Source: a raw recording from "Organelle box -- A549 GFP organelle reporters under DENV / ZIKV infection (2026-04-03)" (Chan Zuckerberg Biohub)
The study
Live human lung adenocarcinoma A549 cells, each well carrying one GFP-tagged organelle marker, were imaged in 3D every 6 h on a spinning-disk confocal in two uninfected wells, one dengue-infected well and one Zika-infected well. The collection allows organelles and cell shape to be compared across these conditions.

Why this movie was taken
It is one field of an uninfected control well (B3); no virus was added. Left panel: GFP-tagged PNPLA2, a marker for lipid droplets, as a maximum projection that may not span the whole cell depth, shown with gamma 0.7 and fixed contrast; the brightest parts can saturate. Right panel: label-free phase reconstructed from brightfield, one plane of the same field. Scale 0.352 µm per pixel. There are only 4 frames, at 0, 6, 12 and 18 h after the first; filming began a few hours after virus was added to the infected wells. Cells can move, divide or detach unseen between frames. Bleaching, drift and focus are not corrected. Predicted nucleus and membrane channels are not shown. The field was not chosen for what it shows and may be uneventful.

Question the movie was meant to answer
Without infection, do the PNPLA2-GFP signal and the cells' number, shape and arrangement change over 18 h, and if so how?

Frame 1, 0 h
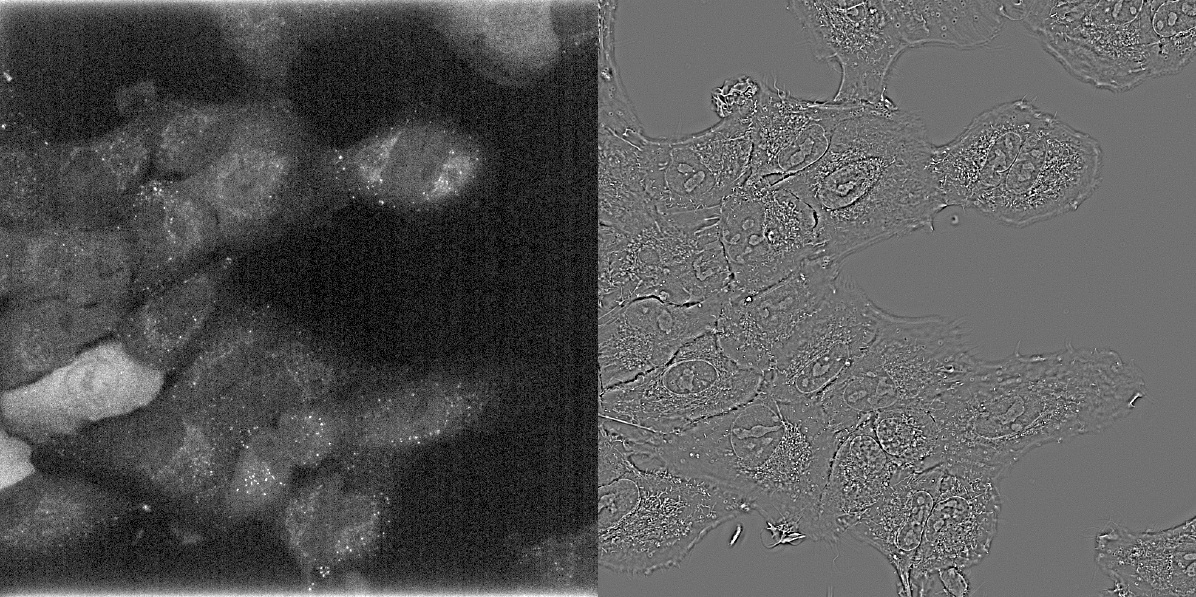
These are A549 cells, a lung adenocarcinoma line with features of alveolar type II cells, making GFP-tagged PNPLA2. PNPLA2, also called ATGL, is the lipase that starts breaking down stored triglyceride. In other work it moves between ER, cytosol and lipid droplet surfaces, and its activity is raised by the co-activator CGI-58 and restrained by G0S2 (PMC3198459). The fatty acids it frees feed mitochondria and membrane synthesis. Dengue capsid protein is known to gather on lipid droplets (PMC2760139), so this uninfected well shows how far the lipase signal and the cells drift on their own.

The cells now form a sub-confluent island covering about 70% of the field, well spread and joined to neighbours, with thin lamellae reaching onto bare substrate. Phase shows intact nuclei with nucleoli and granular perinuclear cytoplasm in most cells, and no clear mitotic figure. Two touching cells in the lower part are compact and so granular that no nucleoli stand out; they could be recent daughters still respreading. Most cells hold PNPLA2 as a dim diffuse pool plus small puncta, probably lipase on droplets, though the GFP alone cannot prove there is lipid beneath. Puncta are abundant in the compact lower cells and in the binucleate cell or close pair at the island's tip, where PNPLA2 also forms two patches flanking the nuclei. They are sparse in others. Two neighbours are far brighter and almost smooth, yet the one mostly in view looks flat and healthy; it probably expresses more tagged protein than its droplets can bind, and the haze could also hide puncta.

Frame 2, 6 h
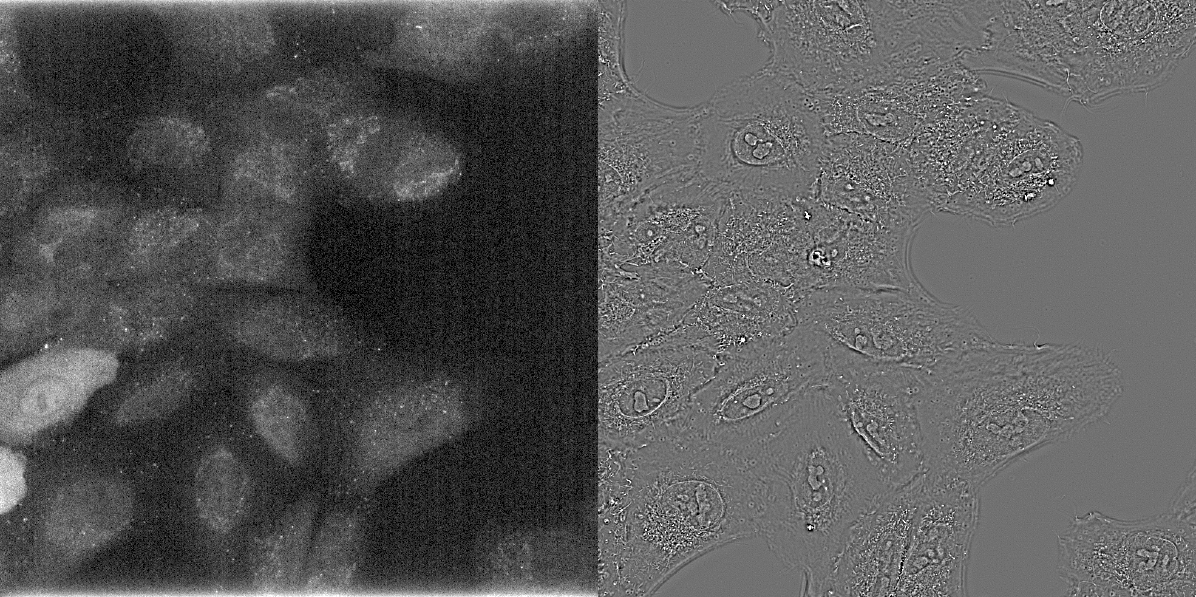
The island is still migrating and spreading without infection, and now covers about 77% of the field. Cells have filled much of the gap between the binucleate cell or close pair and the group above it, so the pair is now joined to that group. The compact, puncta-rich cells of the lower part can no longer be picked out. Flatter cells with thin skirts and clear nucleoli occupy that area, perhaps the same cells spread out, but six unseen hours make tracking and counting uncertain. No mitotic figure is caught.

The main PNPLA2 change is a loss of bright, compact puncta: per covered area they fall to about a third, most steeply in the lower cells, where the lipase now looks mostly diffuse. The typical diffuse level hardly changes, so general bleaching is a poor explanation. Bright puncta also fall, by about half, in three other uninfected fields, so replacement of a few cells is not enough either. Lipase may have left droplets as their lipid was consumed, but phase is softer here, so a focus shift could add to the loss. The pair keeps two PNPLA2 patches flanking its nuclei, somewhat dimmer, rather than gaining a new pattern. A cluster of refractile vesicles inside the island has no matching bright PNPLA2, so it need not be lipid. The two bright cells remain smooth and intact, which fits a lasting difference in expression rather than dying cells.

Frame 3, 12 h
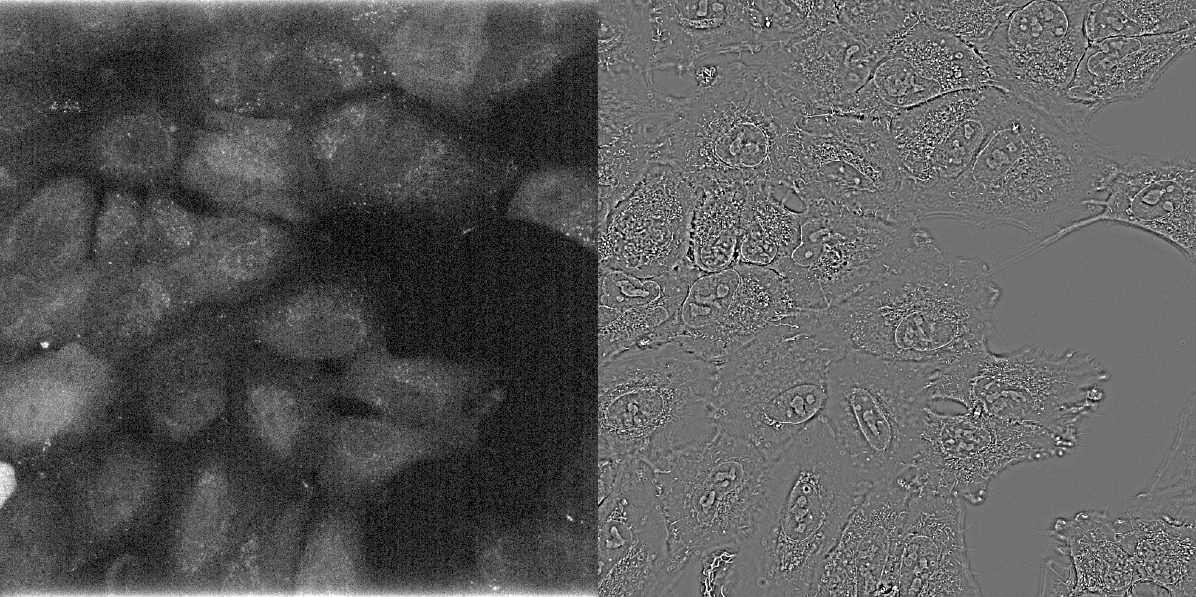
The island is still remodelling and probably proliferating, and cells now cover about 88% of the field. The broad cell that led its outer edge at 6 h is gone, and two smaller cells with ruffled, blebby margins sit in its place, with a small dense body between them where a midbody remnant could lie. At the field's lower corner, two compact, granular cells now fill the place of one spread cell. Two narrow, compact cells also lie side by side inside the island. All three pairs look like daughters that have yet to respread, but no mitosis was caught, so migration could also have put them there. A cell new to this view sits across the gap, with thin processes, probably retraction fibres, reaching back toward the island.

The bright PNPLA2 puncta stay as scarce as at 6 h across the field, while thinning further in the lower cells. Phase is crisp again, so softness of the phase plane at 6 h does not account for their absence, though fluorescence focus was not checked separately. The former binucleate cell or close pair, now more clearly two cells, keeps the PNPLA2 patch on its inner side while the outer patch has faded to scattered puncta. The bright cell mostly in view has dimmed without its bright area growing, so spreading alone is a weak explanation; protein turnover or dilution by an unseen division could contribute. Its even brighter neighbour, now nearly out of view, has not dimmed, which argues against bleaching. Beside the pair, an interior cell has become about half again as bright and mostly diffuse. PNPLA2 level therefore shifts cell by cell in both directions.

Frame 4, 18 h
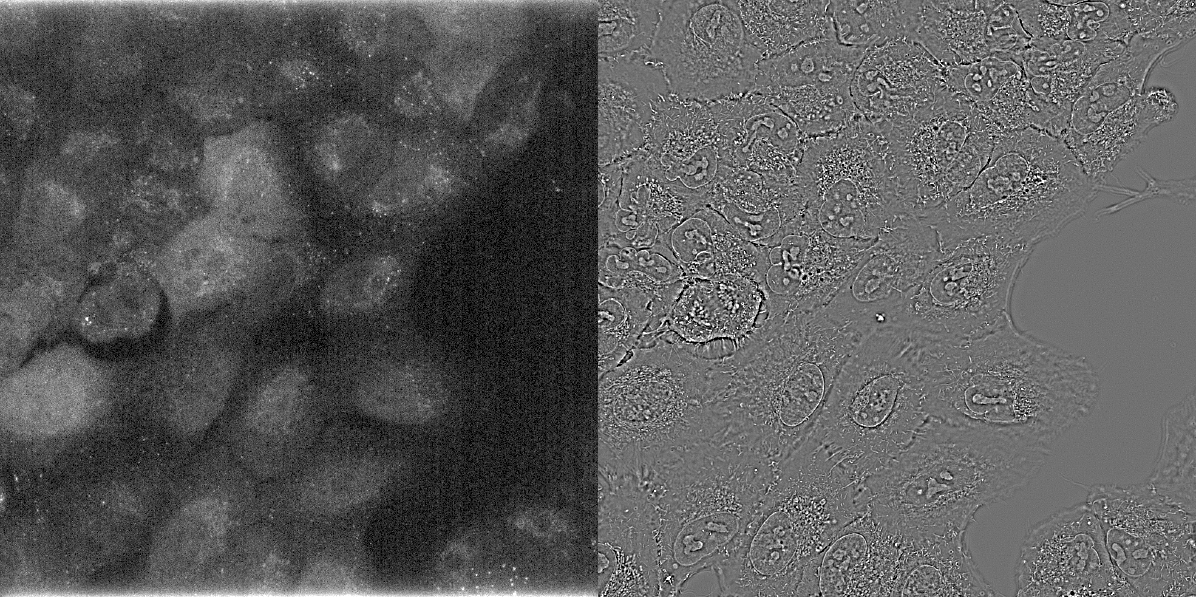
The uninfected island is now getting denser more than larger: it moves further into the gap on its outer side, but cells cover about 89% of the field, almost as at 12 h. The two blebby cells at its outer edge have probably become the two broad, smooth-edged cells now there, each with a wide lamella. The compact pair at the lower corner has likewise given way to two spread cells with clear nucleoli. Both fit post-mitotic respreading, though migration remains possible. The interior is more crowded with small cells, so proliferation is likely. One cell there is compact and granular, with thin fibres spanning a gap along its lower margin, where a spread cell with a clear nucleus lay at 12 h. It is probably that cell contracting, perhaps rounding for division, but no chromosomes are resolved. The cell across the gap has largely left view; the branched process remaining is probably its trailing one.

Bright, compact PNPLA2 puncta remain scarce, at about a quarter of their starting density, and the lower cells have almost none. Local exceptions persist: the former binucleate cell or pair again shows PNPLA2 patches beside both nuclei, and a neighbour below has a clear cluster. So droplet-bound lipase has probably fallen overall while some cells keep or regain it, though the GFP cannot say whether lipid was consumed. Two adjoining interior cells now have bright, mostly diffuse PNPLA2. One was already bright at 12 h; the other has gained about two-thirds, which bleaching cannot explain, though expression, cell thickness or replacement could. The second of the original very bright cells is no longer in view.

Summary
PNPLA2 starts triglyceride breakdown at lipid droplets. Its local signal depends on both how much tagged protein a cell makes and how much binds droplets. At 0 h, A549 cells form a spread, sub-confluent island. Most combine diffuse PNPLA2 with puncta, while two are very bright and nearly smooth. By 6 h the cells have closed much of an inner gap, and bright puncta have fallen to about a third of their density, most steeply in the lower cells. At 12 h two blebby cells replace the broad leading-edge cell, two compact cells replace one at the lower corner, and two more lie side by side inside. These are probably recent daughters, though no mitosis was caught. By 18 h broad cells with smooth lamellae occupy the outer edge, the lower-corner pair has respread, and the island is more crowded. The binucleate cell or close pair keeps PNPLA2 patches beside its nuclei throughout, with the outer one weak at 12 h. The bright cell mostly in view dims mainly by 12 h but stays intact. Growth and migration thus continue while bright droplet-like lipase spots become scarcer and diffuse levels shift cell by cell.

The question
Largely answered for this field. Without infection, cell number rises, from roughly 25 nuclei by eye at 0 h and 6 h to nearly 40 at 18 h, probably through division plus cells moving in. Cell cover grows from about 70% to 88% by 12 h, then barely changes while the interior becomes denser with smaller cells. Most cells stay flat and nucleated, with no widespread death. Bright, compact PNPLA2 puncta fall to about a third per covered area by 6 h, stay low at 12 h and reach about a quarter by 18 h. The typical diffuse level stays steady, and bright puncta also decline in three other uninfected fields from two wells. This is a consistent drift without infection, so a fall in puncta in infected wells should not be read as viral by itself. Its cause is open: droplet consumption, lipase release, or an imaging change shared by the plate. One very bright cell dims, one interior cell brightens by 12 h and another by 18 h. Six-hour gaps and uncorrected fluorescence focus prevent firm tracking or exact rates.

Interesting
1. Diffuse PNPLA2 signal overlies the nuclei of several flat lower cells at 6 h. It could be nuclear protein, or cytosol above and below the nucleus summed by the projection. Confidence is moderate for the overlap and low for nuclear entry. Single optical slices with a nuclear dye, and staining of endogenous PNPLA2, would test it.

2. The brightest cells are almost smooth from 0 h, while dimmer ones show clear puncta. Excess lipase may exceed droplet binding, or deplete droplets by lipolysis. The contrast is clear; the cause is uncertain, since haze can hide puncta. Neutral-lipid staining across expression levels, with a catalytically dead mutant or the human ATGL inhibitor NG-497, would separate these; atglistatin would not serve, because it is ineffective on human ATGL (PMC9011347). The same test would show whether the early loss of bright puncta reflects droplet consumption.

3. A compact, granular cell at 18 h keeps fibres across the gap at its lower margin, where a spread cell lay at 12 h. It may be rounding for mitosis or being squeezed by crowding. Contraction is likely, its purpose is not known. Imaging every few minutes with a DNA marker would decide.

